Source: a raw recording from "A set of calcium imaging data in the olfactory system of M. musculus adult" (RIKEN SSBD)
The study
In vivo two-photon GCaMP imaging of the adult mouse olfactory system (sensory neurons, their axon terminals in glomeruli, mitral/tufted cells), comparing activity during nasal airflow and during odors at several dilutions.

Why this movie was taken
It is one of many odor trials, here jasmone (1:100, inferred from the file name) in a living, tracheotomized mouse. GCaMP3 (brighter when calcium rises) is in mitral/tufted cells; the signal is inferred to be from dendrites in glomeruli. Artificial sniffing, one cycle per 0.6 s, is also inferred. Both panels show the same 509 x 509 µm field (1.99 µm per pixel). Left: fluorescence in gray, lightly smoothed. Right: dF/F against the mean of 48-53 s, 4 µm blur; black no change, red +30%, yellow +80%, white +150% or more, blue -25%, cyan -50%. 88 frames, 0.429 s apart, 3-frame running mean, cover 39.9-77.3 s of an 81 s recording. Stimulus times are not recorded; odor onset near 55 s is only inferred from sampled trials of the series, and offset is unknown. No motion or bleaching correction; detector offset not subtracted. Single sniffs are not resolved; fast flicker or banding may be aliasing.

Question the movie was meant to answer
Does mitral/tufted calcium signal change around the odor period, and if so where, when and in which direction?

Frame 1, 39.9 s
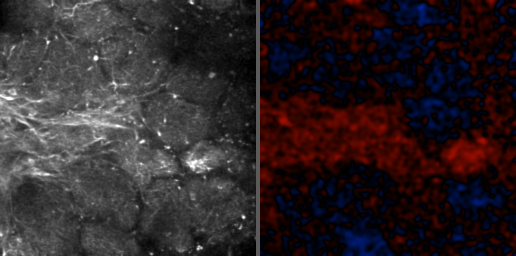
Mitral and tufted cells are the output neurons of the olfactory bulb, and GCaMP3 here reports calcium in their dendrites. Each cell typically sends one apical dendrite into a glomerulus, where its tuft receives glutamate from sensory axons that share one odorant receptor type. Periglomerular and other local interneurons inhibit these circuits, so an odor can raise calcium in some glomeruli and lower it in others. Airflow alone can also drive the pathway, because many sensory neurons respond to mechanical stimulation, so artificial sniffing probably sets part of the resting activity. The trial asks how jasmone shifts that activity.

The tufts fill rounded glomeruli, roughly 60-130 µm across and separated by darker borders, while labelled processes, probably dendrites, run between them in a dense bundle. One glomerulus beyond the bundle's end has especially bright resting fluorescence. About 15 s before the inferred odor onset, that glomerulus sits about 14% and the bundle region about 8% above their own 48-53 s level, whereas several other glomeruli sit slightly below theirs. Because the reference comes later, this cannot be odor excitation. Airflow-driven activity is the likely cause: the bundle stands high at this same moment in two repeat trials, which favors a sniff-timed signal over chance fluctuation, and this first frame averages only two samples, so it shows sniff phase more strongly than later frames.

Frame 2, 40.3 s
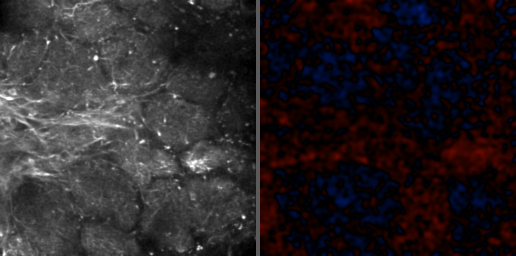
Calcium in the dendrite bundle and the tissue around it falls back toward its 48-53 s level within one frame, from about 8-9% to 2% above it, and the brightly resting glomerulus beyond the bundle's end halves its elevation from about 14% to 7%. No odor should be present yet, so this is background activity, not a jasmone response. The dendrites keep their positions, so tissue drift is not the cause.

A brief burst of mitral/tufted activity could end this way as calcium is pumped out and GCaMP3 releases it. More likely, the cells are following the artificial sniff and much of the drop is in the averaging: the first frame pools two samples and this one three, and three samples nearly cancel a rhythm that returns about every 3.5 frames. The affected area crosses tissue boundaries, as a shared sniff-phase signal would. The large glomerulus beside the bundle changes by no more than flicker. Any odor response will need to outlast swings like these.

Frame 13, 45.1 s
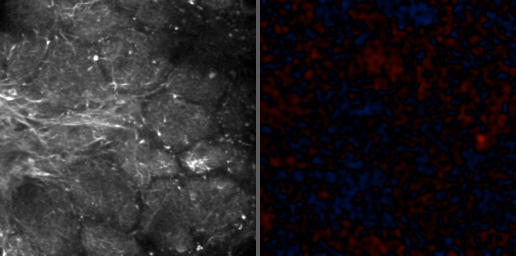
The mitral/tufted network is still fluctuating at rest, and the fluctuations now look partly glomerulus by glomerulus. Dendritic calcium in one glomerulus above the bundle, near or slightly below its reference at first, rises from about 42 s, peaks modestly near 43.3 s and has mostly faded by now. That elevation fits the glomerulus's outline, so shared input to its tufts, from airflow-sensitive sensory axons or spontaneous release, is probably part of the cause. Sister mitral/tufted cells in one glomerulus are known to be coupled electrically and by spilled glutamate, which could help them rise together.

A weaker rise across much of the field accompanies that peak, so uneven sampling of sniff phases may also contribute. The brightly resting glomerulus drops to its reference, rises weakly again and returns, so its early elevation was also a fluctuation. A small glomerulus at the field's edge stays mildly below its reference throughout, suggesting slower change. With odor onset still about 10 s away, jasmone should explain none of this.

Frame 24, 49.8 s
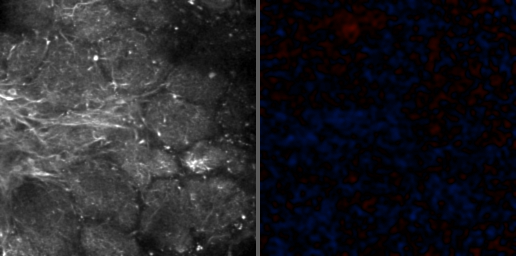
The mitral/tufted network is still shifting around its resting level, with individual glomeruli changing on their own schedules. The small glomerulus at the field's edge, the one I thought was changing slowly, dips furthest near 46.3 s, to about 10% below its reference, then returns to it by about 48.5 s. Its low phase was therefore a lull lasting several seconds with a fairly quick end, perhaps a pause in sensory input or a bout of periglomerular inhibition. A glomerulus between it and the upper corner goes from mildly low at 48.9 s to near or just above reference at 49.8 s, so the two do not move together, which argues for partly local drive.

Calcium across the dendrite bundle rises weakly near 47.6 s, fades, and is slightly below reference now. This again crosses tissue boundaries, so uneven sampling of sniff phases remains as likely as a shared burst. We are now inside the reference window, so these small, opposing swings show how variable the baseline is. No sustained change is visible before the inferred odor onset.

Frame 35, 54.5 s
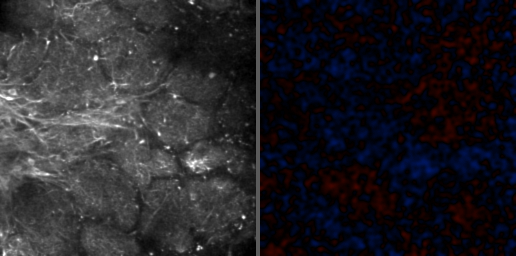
Mitral and tufted dendrites are probably following the artificial sniff, with no jasmone response yet. Calcium in the dendrite bundle is weakly above reference near 50.6, 51.9 and 53.7 s and weakly below in between, including now. A 0.6 s sniff sampled every 0.43 s should appear as a roughly 1.5 s rhythm, close to this spacing, and the running mean would shrink it. Repeated swings like these now favor sniff-phase sampling over the separate bursts I considered earlier for the bundle. The underlying drive could be airflow exciting sensory axons, followed by periglomerular inhibition, on each cycle.

Glomeruli do not all share this timing. As the bundle rises at 50.6 s, a glomerulus beyond its end is slightly low, and at 53.7 s a glomerulus above it is low. Differing sniff phases, known among mitral/tufted cells, or local input could explain this. The brightly resting glomerulus is mildly low now, but that is still within baseline variation.

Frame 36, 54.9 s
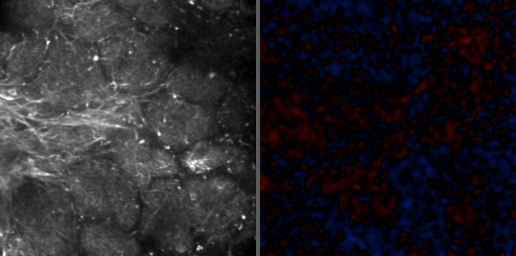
Jasmone has not visibly engaged the mitral/tufted network yet, even though the inferred odor onset is now. Calcium in the dendrite bundle, slightly low at 54.5 s, is weakly above reference again. With the earlier highs at 50.6, 51.9 and 53.7 s, the spacing runs about three, four and three frames. An undersampled 0.6 s sniff would return every 3.5 frames on average, so this supports airflow-locked activity as the bundle's main rhythm, and the rise needs no odor to explain it.

The brightly resting glomerulus climbs most of the way back to its reference, so its low was brief and does not look like odor-evoked inhibition. A glomerulus just below the bundle stays mildly high through both frames, while its neighbour stays mildly low, so their tufts probably receive different drive or follow different sniff phases. Both offsets remain baseline-sized; a jasmone response would have to grow or persist over several sniffs.

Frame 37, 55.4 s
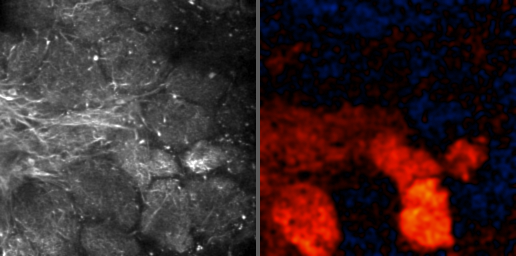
Jasmone has probably reached the nasal epithelium, and a subset of glomeruli now switches on together within about one frame, near the inferred odor onset. Calcium rises most, by roughly 35% on average, in the tufts of a glomerulus below the bundle's end. A large glomerulus near the field's lower edge and the small ones at the bundle's end follow at about 20-25%, and the brightly resting glomerulus rises slightly less. These rises far exceed baseline swings.

The large glomerulus between the two strongest lower responders stays at its reference, so this is selective drive, not a field-wide sniff effect. Sensory axons whose receptors bind jasmone are probably releasing glutamate onto these tufts, depolarizing them and admitting calcium. The mild offsets at 54.9 s predicted nothing: the low neighbour is now the strongest responder, and the high one has fallen to baseline.

The bundle rises weakly but broadly, by about 8-9%, perhaps from activity in its dendrites or out-of-focus tufts. The running mean shows the first active sample one frame early and flattens the step.

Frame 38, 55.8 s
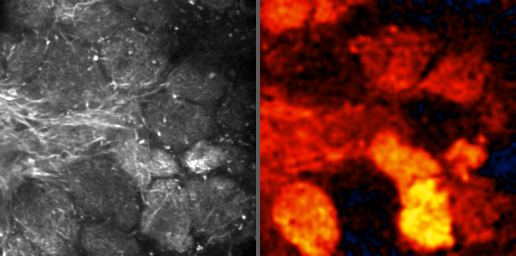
The jasmone response is both strengthening and spreading to more glomeruli. Calcium in the strongest responder reaches roughly 70% above reference, the large lower glomerulus and the small ones at the bundle's end climb to about 45%, and the bundle brightens to about 20-25%. Tufts above the bundle now join in two adjacent glomeruli, as do those in the field's upper corner, while the strongest responder's outer neighbour rises weakly. Sensory axons probably keep releasing glutamate, with the running mean spreading part of the climb.

If each frame is scanned from top to bottom, an onset partway through would reach the upper glomeruli one frame late, so the order I reported at 55.4 s, and the subset it implied, may largely be scan timing. That cannot explain the strongest responder's outer neighbour, which shares its scan lines yet was still at baseline at 55.4 s; its receptors may have weaker or slower drive.

Selectivity still holds: the glomerulus between the two strong lower responders, and another between the bundle's end and the newly active pair, stay near reference. Their receptors may not bind jasmone, or inhibition may offset weak drive.

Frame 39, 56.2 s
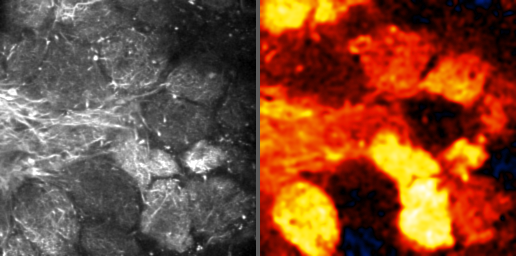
Jasmone drive is still building in the responding tufts. Calcium in the strongest responder reaches roughly 100% above reference, the large lower and bundle-end glomeruli about 80%, and the brightly resting one around 60%. The strongest responder has climbed in three nearly equal steps since 54.9 s, which is how the three-frame mean would draw one abrupt rise, so sensory axons may have reached strong glutamate release within about one sniff.

The upper-corner glomeruli roughly double to about 75%, close to the large lower one, which supports scan timing as a reason for their apparent lateness. The adjacent pair above the bundle now separates: similar at 55.8 s, the outer reaches about 55% while the inner slows near 30%. Their scan lines overlap, so this probably reflects weaker receptor drive or earlier periglomerular inhibition. Small glomeruli at the field's sides join more gradually.

The two weakly affected glomeruli sit only about 4% above reference beside intense activity, so neither spillover nor lateral inhibition visibly dominates their net calcium.

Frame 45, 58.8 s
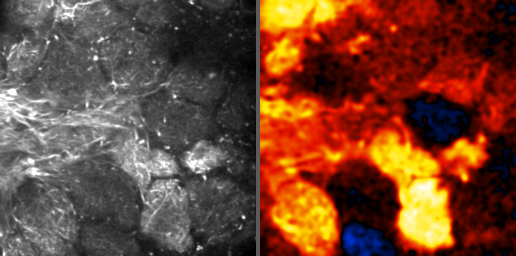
Jasmone activity is sorting into sustained, transient, delayed and suppressed glomeruli. Tufts of the strongest responder peak near 57.1 s at about 117% and ease to about 100%, while the bundle-end, upper-corner and large lower glomeruli lose a fifth to a third of their peaks, so sensory drive probably continues while adapting. The pair above the bundle and the strongest responder's outer neighbour peak near 56.7 s and fall most of the way back. Receptor adaptation or feedback inhibition of weakly driven glomeruli could cut them short. A small glomerulus at the field's side, near the upper corner, instead climbs steadily to about 60%, and one on the upper edge reaches 20%, perhaps through slower recruitment.

The glomerulus between the bundle's end and the pair first rises to about 5% above reference, then crosses below it near 57.5 s and settles roughly 3-5% under. One at the lower edge, already slightly low at 56.2 s, falls to about 10% below. Both drops are small but respect glomerular outlines. Periglomerular or short-axon cells could silence resting activity there; reduced sensory release is at least as plausible, since in other mice suppressed mitral/tufted calcium nearly always came with less glutamate input (PMC8059884). The large glomerulus between the lower responders stays near reference, so proximity alone does not decide it.

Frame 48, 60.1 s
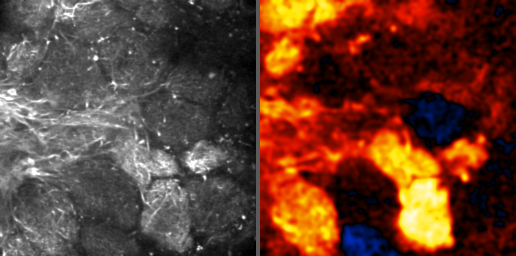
The mitral/tufted network is settling into a sparser pattern, with strong responders declining slowly while weak excitation fades. Tufts of the strongest responder ripple between about 90% and 100%, and the late riser at the field's side is nearly steady near 57%, so it has reached a plateau. The upper-corner glomeruli drop from about 85% to 70%, and the bundle-end and large lower glomeruli lose only a little calcium, so jasmone is probably still driving their sensory axons through some adaptation. The ripple returns about every 1.5 s, as the sniff would when sampled at this rate, so the drive is probably still arriving sniff by sniff. A second late riser, on the upper edge, reaches about 30%.

The outer glomerulus of the pair above the bundle keeps falling, from roughly 25% to 12%, as do the bundle and the weak signal across the upper field. This decline has lasted longer than GCaMP3 decay alone should, suggesting waning drive or continued feedback inhibition. Light spreading from strong responders should have persisted with them, so it is probably not the main source.

The glomerulus beyond the bundle's end stays about 3-5% and the lower-edge one about 10% below reference, consistent with reduced input or inhibition sustained by the odor.

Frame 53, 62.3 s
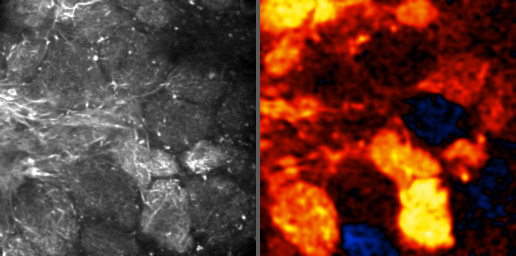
The responding network is still reorganizing within the sustained odor response: some mitral/tufted populations gain calcium while the stronger ones slowly lose it. Tufts in the outer glomerulus of the pair above the bundle reverse their fall, climbing from about 12% to 26% by 61.0 s and easing to 22% since, while the inner one stays near 5-7%. A glomerulus at the nearby field edge rises similarly. In two repeat trials the outer glomerulus rises at this same time, so the wave is tied to the odor or sniff sequence rather than being a chance fluctuation; waning drive alone, which I suggested at 60.1 s, is not enough for it. The late-rising upper-edge glomerulus dips, then climbs to about 45%.

Calcium declines in the bundle-end glomeruli, and the late riser leaves its plateau, to about 45%. The large lower glomerulus recovers to about 60% near 61.4 s before dropping below 50%. Receptor adaptation or feedback inhibition could cause such losses; after longer odor exposure in other mice, glomerular habituation was traced mainly to sensory neurons (PMC4585128). The strongest responder's outer neighbour, once weakly excited, has returned to its reference. The two suppressed glomeruli stay low.

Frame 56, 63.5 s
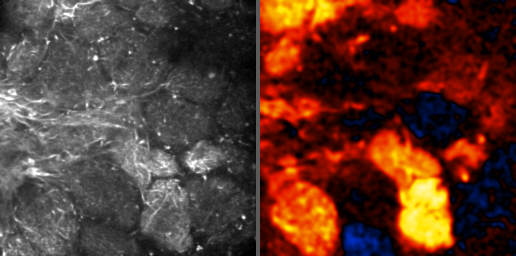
Jasmone drive still holds the strongest tufts active, while weakly excited parts of the network lose calcium. The strongest responder stays near 85%, the bundle-end and large lower glomeruli near 50%, and the upper-corner ones ease from about 75% to 65%, so sensory axons are probably still releasing glutamate and odor removal is an unlikely explanation for the losses elsewhere.

Tufts in the outer glomerulus of the pair above the bundle fall to roughly 15%, so their recovery was a passing wave rather than a new plateau. The upper-edge glomerulus also weakens, to about 32%. The strongest responder's outer neighbour now averages 2-4% below reference. That is barely beyond its baseline swings, and it stays at or above reference at this time in two repeat trials, so inhibition overtaking its early excitation is only a possibility.

A strip in the bundle's far part dips slightly below reference while the bundle as a whole stays active. That dip is baseline-sized and comes with a broad decline above, so sniff-phase sampling may explain it. The lower-edge glomerulus remains about 10% low and the one beyond the bundle about 3%.

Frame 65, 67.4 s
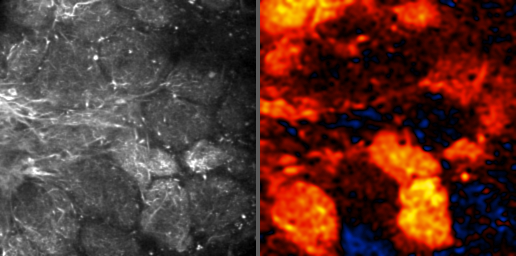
Suppression is lifting in one part of the network before the strongest jasmone response starts to weaken. The suppressed glomerulus between the bundle's end and the pair stays about 3-5% below reference until about 65.7 s, then returns to reference within about two frames. The tissue shifts sideways by under 1 µm in these same frames, but the glomerulus also recovers before odor offset in two repeat trials without a shift at that time, so the change is probably real. The lower-edge glomerulus recovers only a little, to about 8% below, so suppression is not being released everywhere at once. Inhibition of that one glomerulus may be fading, or its own sensory input returning.

Tufts of the strongest responder hold near 80% until 67.0 s, having lost about a third of their peak over 10 s, then fall to about 58% by 67.4 s; the large lower glomerulus eases slightly. This could be the start of odor removal or stronger adaptation, but one late drop cannot decide between them.

The pair's outer glomerulus dips to 13% near 66.1 s and brightens again to over 20% by 67.0 s. It swings at nearly the same times in the repeats, so its waves follow the odor or sniff sequence, perhaps through uneven sampling of sniff phases.

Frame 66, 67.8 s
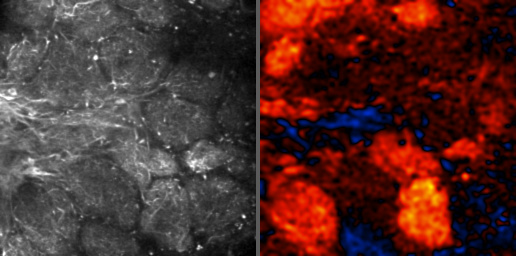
Jasmone drive is probably ending, because the main responders now lose calcium together. Tufts of the strongest responder fall again, from roughly 58% to 42%, while the bundle-end glomeruli halve to about 25%, the large lower one drops to about 30% and the upper-corner ones to around 36%. After some 12 s of mostly separate time courses, this shared fall favors odor removal over the stronger adaptation I left open at 67.4 s. Glutamate release is probably waning, with GCaMP3 decay and the running mean slowing the visible decline.

Shutdown is not uniform: the upper-edge glomerulus holds near 37%, and the late riser even gains, from about 31% to 36%, so their drive may outlast the others' or an inhibition on them may be lifting. The suppressed glomerulus beyond the bundle rises about 4% above reference, consistent with inhibition lifting or its input returning, but the lower-edge one stays low.

A strip of the bundle sinks further below reference, perhaps from lingering inhibition of its dendrites. The small sideways tissue shift just before could exaggerate this along such thin processes.

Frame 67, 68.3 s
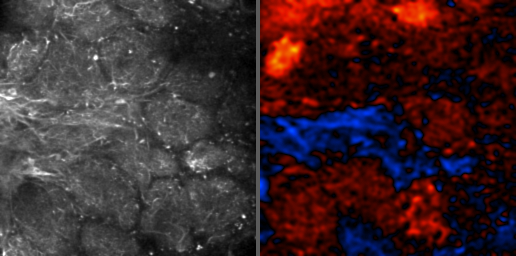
Most of the jasmone response is now collapsing, and some mitral/tufted dendrites overshoot to below their resting calcium. In one frame the strongest responder falls from about 42% to 12% and the large lower glomerulus to 10%, strengthening the case for odor removal. The bundle-end and brightly resting glomeruli drop from roughly 15-25% to about 5% below reference, and the bundle's dip widens to join them. Lingering periglomerular or granule-cell inhibition, reduced sensory release, or an afterhyperpolarization could cause this once excitation stops. A tissue or focus shift is an unlikely main cause: the same undershoot appears at this moment in two repeat trials, whose tissue shifted at other times, and the glomerulus between the lower responders does not dim.

The late riser climbs further, to about 39%, as the others collapse, and the upper-edge glomerulus stays near 36% while the upper-corner glomeruli decline to about 23%. The upper-edge and upper-corner glomeruli share scan lines, so scan timing cannot explain their difference; longer-lasting sensory or local excitation could. The glomerulus beyond the bundle is now about 8% above reference, while the lower-edge one remains suppressed.

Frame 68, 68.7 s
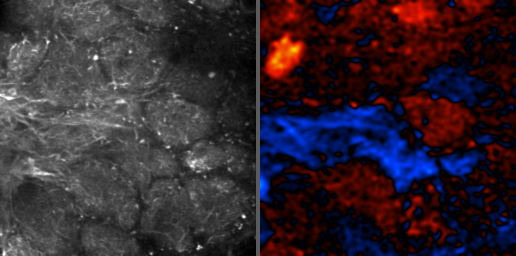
The circuit is now showing rebounds of opposite sign as jasmone excitation fades: some glomeruli that were excited fall below their resting calcium, while one that was suppressed rises above it. Tufts at the bundle's end sink from about 5% to 16% below reference, and the brightly resting glomerulus dips further, to about 8% below. This deepening stops sharply at the unresponsive glomerulus and exceeds the bundle's own change, so a focus shift is unlikely as its cause. Lingering periglomerular inhibition, or sensory axons releasing less glutamate than at rest, could explain it. The formerly suppressed glomerulus beyond the bundle sits about 11% above reference, perhaps through disinhibition or returning input, while the outer glomerulus of the early pair just above it dips about 6% below.

The strongest responder falls to roughly 4% and the large lower glomerulus to near reference. The upper-edge glomerulus finally declines, leaving the late riser alone near 40%, about 10% higher than just before the collapse, so it gained calcium as the others lost it. The lower-edge glomerulus is less deeply low, so its suppression may now be lifting as well.

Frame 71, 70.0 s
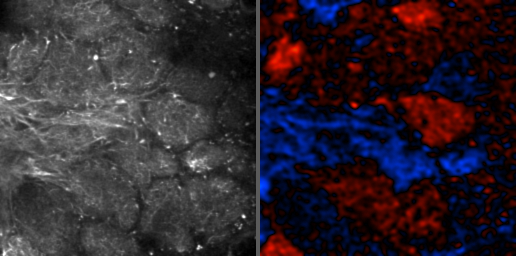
The circuit is relaxing after the odor, but its opposite-signed rebounds do not share one clock. In the formerly suppressed glomerulus beyond the bundle, tuft calcium edges up from about 11% to 13% above reference and levels off. This sustained rise, sharply confined to its outline, looks like a true rebound, probably release from inhibition or returning airflow drive.

The bundle-end undershoot deepens to about 19% below reference at 69.1 s, then eases to around 11%, and the bundle's dip becomes patchier. The brightly resting glomerulus instead stays about 10% low, so recovery is partly local. Lingering inhibition or reduced sensory release remains plausible; the thin streaks along bundle processes fit the sub-micrometre tissue shift before the collapse, but the broad dip does not.

The late riser finally fades from near 40% to 20%, so its excitation was delayed at both ends. The upper-edge glomerulus declines to about 20%. The large lower glomerulus slips just below reference, while the lower-edge one has nearly recovered. Tufts at the lower corner, active by about 10-20% during most of the odor, had fallen to 3% at the collapse and now climb back to about 16%, so their excitation paused and returned, perhaps with airflow drive or waning inhibition.

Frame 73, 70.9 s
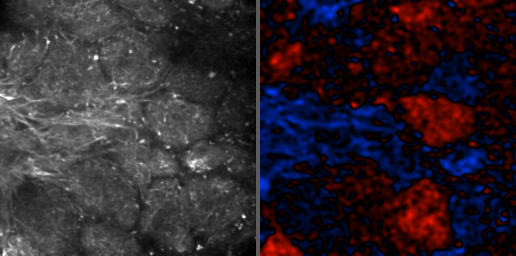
Tufts of the strongest jasmone responder become active again after their collapse, while the rest of the network mostly drifts back toward rest. Their calcium rises from roughly 6% to 12% above reference, mostly by 70.4 s. The rise fills the glomerulus but not its neighbours: the unresponsive one beside it slips toward reference and the outer one becomes slightly lower. That makes a shared sniff-phase effect unlikely. Renewed sensory release, from residual odor or airflow, or fading inhibition could be responsible. The running mean could stretch one brief burst across both frames, so a sustained rebound is not yet established.

The bundle-end undershoot eases to about 3% below reference, while the brightly resting glomerulus stays about 9% low and streaks along the bundle persist. Inhibition may thus be lifting from bundle-end tufts first. The formerly suppressed glomerulus beyond the bundle plateaus near 12%, supporting a true rebound. The late riser and upper-edge glomerulus continue fading, to about 11-14%, so their excitation is ending as the strongest responder's returns.

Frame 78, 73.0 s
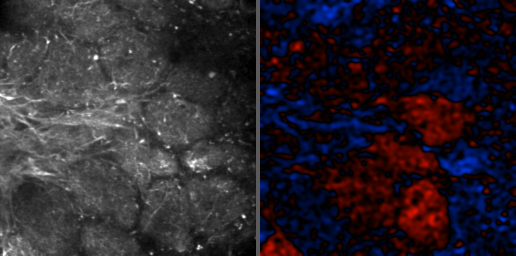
The bundle-end tufts escape their post-odor undershoot and move slightly above resting calcium, while the brightly resting glomerulus next to them stays about 10% low. This supports inhibition lifting there first. Their calcium crosses reference between 71.3 and 71.7 s, weakens by 72.6 s and reaches roughly 9% above by 73.0 s. Two highs three frames apart fit the earlier sniff-sampling rhythm, so returning airflow drive may ride on the recovery.

The strongest responder holds near 11-15% for two seconds, its rise sharply confined to its outline. This is too long for one averaged burst, so the rebound I left unproven at 70.9 s is sustained. The formerly suppressed glomerulus beyond the bundle dips briefly but stays about 10% elevated, again favoring a lasting shift in drive or inhibition.

The late riser and upper-edge glomerulus fade nearly to reference, ending their delayed excitation, and the lower-corner tufts begin to lose theirs. Most of the bundle recovers to within about 5% of reference; the thin dark streak along its processes is mostly the small lateral tissue shift, not lasting suppression.

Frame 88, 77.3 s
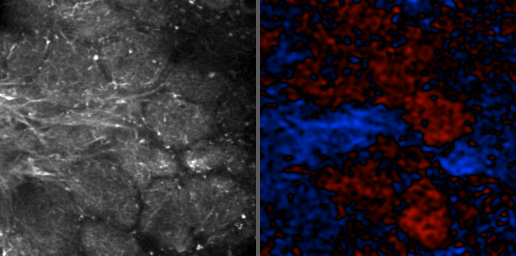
The circuit has not returned to one common resting state; neighbouring glomeruli still gain and lose calcium separately. The strongest responder's tufts stay about 10-15% above reference, easing to about 9% by the end. Bundle-end tufts climb to about 15% by 76.4 s while the formerly suppressed glomerulus beyond the bundle declines to about 3%. By 77.3 s the two have swapped: the bundle-end tufts are near reference and the other has recovered to about 8%. Before the odor these two followed the sniff in nearly opposite phase, so this last swap probably reflects sniff phase rather than mutual inhibition.

The brightly resting glomerulus partly recovers, then sinks again as the bundle dips to about 7-10% below reference. This final frame averages only two samples, so the sniff rhythm shows more strongly, and the same dip ends both repeat trials. A new bout of inhibition or a focus shift is therefore not needed. Meanwhile, the lower-corner tufts lose their excitation.

Overall, calcium changed selectively from about 55.4 s: many glomeruli were excited, fewer were weakly suppressed, and some offsets outlasted the main collapse by nearly 10 s.

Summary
Mitral/tufted dendrites collect odor input in glomeruli, while local interneurons can oppose it. Before odor, their calcium fluctuates modestly (39.9-54.9 s); the bundle and its neighbours carry a rhythm of about 1.5 s, as an undersampled 0.6 s sniff should. From about 55.4 s, jasmone probably drives sensory axons to release glutamate onto selected tufts. Calcium in the strongest glomerulus peaks near 117% above reference at 57.1 s and declines slowly to about 80% by 67.0 s. Weaker responders rise and mostly fade by 58-60 s, a late riser plateaus near 60%, and two glomeruli drop about 3-5% and 10% below reference, through reduced input or interneuron inhibition. The large glomerulus between the strong lower responders stays within about 8% of reference.

The main excitation collapses at 67.4-68.7 s, probably as odor leaves. The bundle-end tufts then undershoot to −19% and the brightly resting glomerulus to −11%, the suppressed glomerulus beyond the bundle overshoots to +13%, and the late riser gains briefly, fading only by 73 s. The strongest responder rebounds to 10-15% from about 70.4 s. Glomeruli are still changing separately at 77.3 s.

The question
Yes: mitral/tufted calcium changes around the inferred odor period, and this movie answers the question partly. Where and in which direction are clear. Frames at 55.4-56.2 s show selective excitation, 60.1 s shows excited, suppressed and unresponsive glomeruli side by side, and 68.3 s shows the collapse with late responders still active. The main changes far exceed those at 39.9-54.9 s, and two repeat jasmone trials reproduce the main excitation, suppression and rebounds glomerulus by glomerulus.

Exact latency and offset are not resolved, because valve times are missing and the running mean blurs steps. Without a blank trial, repetition cannot prove that jasmone itself is the cause. The bundle's small swings follow sniff phase, and they look largest in the first and last frames, which average fewer samples.

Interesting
1. Opposite-signed rebounds follow the odor. Bundle-end tufts undershoot while the suppressed glomerulus beyond them overshoots from 68.3 s. This could mean lingering inhibition and disinhibition, or changed sensory release. I am fairly sure both are real: they recur in the repeats, where the small tissue shift falls at other times. Glutamate imaging on these tufts, then local GABA-receptor block, would separate the causes.

2. The late riser climbs until about 58.8 s, sags to about 31%, then gains to about 41% just as the strongest responder collapses, in the repeats too. Slow receptor recruitment, lasting local excitation, or release from inhibition could explain this; similarly slow and prolonged glutamate signals are known on mitral/tufted dendrites (PMC8059884). The timing is clear, but the cause is a guess. Imaging sensory axon terminals in the same glomerulus, across concentrations, would separate them.

3. Suppression is weak and follows glomerular outlines but not simple proximity: one glomerulus beside strong responders stays nearly unchanged while others fall. Sparse interneuron wiring is plausible, since strong lateral inhibition came from only about 5% of surrounding glomeruli in anesthetized mice (PMC6367436). Reduced sensory glutamate is at least as likely, because it nearly always accompanied suppressed mitral/tufted calcium elsewhere (PMC8059884). Glutamate imaging or silencing short-axon cells would test it.

